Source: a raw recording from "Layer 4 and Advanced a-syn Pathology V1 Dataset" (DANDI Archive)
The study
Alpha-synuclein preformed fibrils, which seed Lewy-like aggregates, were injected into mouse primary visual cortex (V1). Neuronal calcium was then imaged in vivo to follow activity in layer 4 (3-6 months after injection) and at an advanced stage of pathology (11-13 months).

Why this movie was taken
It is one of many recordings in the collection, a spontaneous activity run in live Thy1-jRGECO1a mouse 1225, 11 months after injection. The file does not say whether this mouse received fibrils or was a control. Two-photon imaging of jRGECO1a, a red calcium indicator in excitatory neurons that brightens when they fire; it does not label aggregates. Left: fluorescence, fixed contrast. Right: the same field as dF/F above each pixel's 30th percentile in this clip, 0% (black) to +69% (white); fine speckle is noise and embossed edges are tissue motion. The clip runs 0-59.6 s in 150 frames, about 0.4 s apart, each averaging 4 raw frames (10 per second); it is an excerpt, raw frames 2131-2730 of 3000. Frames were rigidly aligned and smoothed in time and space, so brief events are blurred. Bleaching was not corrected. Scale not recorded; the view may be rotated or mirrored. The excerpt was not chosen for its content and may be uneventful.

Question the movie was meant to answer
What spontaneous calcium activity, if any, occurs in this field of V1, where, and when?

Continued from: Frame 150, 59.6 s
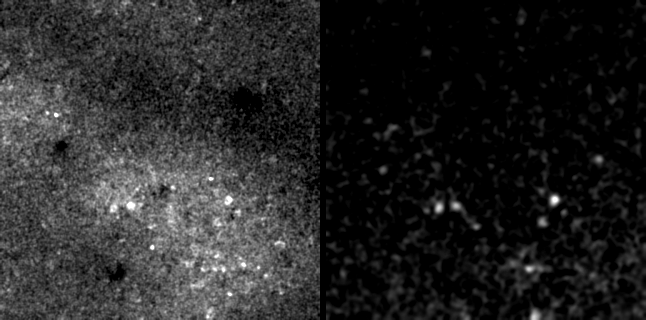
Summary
Excitatory neurons in this V1 patch fire in local bouts, and many more join in partway through. Spikes admit calcium, jRGECO1a binds it and brightens, and clearance dims it within a frame. Until about 22 s only about three sites were lit at a time: a near-edge profile at 2.0, 5.6, 9.6 and 22.4 s, a two-peaked event beside a steady punctum (2.8 and 4.8 s), and a site below the irregular gap at 14.0 s. From 23 to 28.4 s roughly ten to seventeen sites lit across the field, many of them ring-shaped and probably cell bodies, with neuropil lifts of up to about 15%. The tissue was displaced sideways from 24 to 28 s. All fell quiet by 29.6 s, then activity returned at about eight to thirteen sites until 45 s and fewer later. Far-side neighbours fired in changing combinations (23.2, 27.6, 31.6 s), a tissue-edge ring fired from 32.8 to about 42 s, near and central sites at 38-45 s, and a far-side pair at 48-54 s and again by 58 s.

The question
Largely answered. Spontaneous activity is present: sparse and asynchronous at first, then a broad recruitment at 23-28.4 s and a more active state after about 31 s, mainly in the brighter neuropil and at a few outlying cells. Local brightening against a quiet field is the best evidence: below the irregular gap (14.0-15.2 s), at the near edge (22.4 s) and in the far-side pair (48-54 s). Movement clouds 17.2-18.0 s and 23-28 s, but a similar texture change at 17.6 s lit fewer sites, and the later activity came with unlit tissue looking much as before. The diffuse lifts at 6.8 and 58.4 s left that texture unchanged, so brief neuropil activation is plausible there. Behaviour was not recorded, so arousal or movement as the drive is inferred. Spike counts and brief events cannot be resolved at this sampling. With treatment unknown and no matched control group, the movie says nothing about effects of fibrils.

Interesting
1. The number of active sites rose at 23 s, during movement, and stayed higher afterwards. A change in arousal or behavioural state could recruit many cells; a small depth shift that exposed others is the rival for 23-28 s. Moderately confident in the rise, less so in the cause. Test: record pupil and running, and image several planes with a calcium-independent reference label.

2. Far-side neighbours fired in overlapping bouts but swapped partners and leaders. Their ring shapes favour neighbouring neurons with partly shared input over branches of one cell. Moderately confident. Test: longer volumetric imaging with motion correction, and pairwise correlations against shuffled data.

3. Some cells stayed bright for many seconds, notably the tissue-edge ring (32.8-42 s) and an outlying cell (about 31-48 s). The indicator halves within 110-180 ms in Thy1-jRGECO1a mice (PMC6181368), so repeated spiking is likelier than a slow sensor, and the surrounding tissue argues against drift. Altered calcium handling remains possible. Test: targeted electrical recording, and comparison of fibril-injected and control mice.

4. Several puncta, such as one of the pair near the small vessel-like gap, changed little throughout. They may be indicator trapped in lysosomes, as reported for jRGECO1a in mouse V1 (PMC4846379), or autofluorescent lipofuscin; being steady does not make them synuclein. Low confidence. Test: spectral imaging, indicator-negative mice, then LAMP1 and phospho-synuclein staining of the same field.

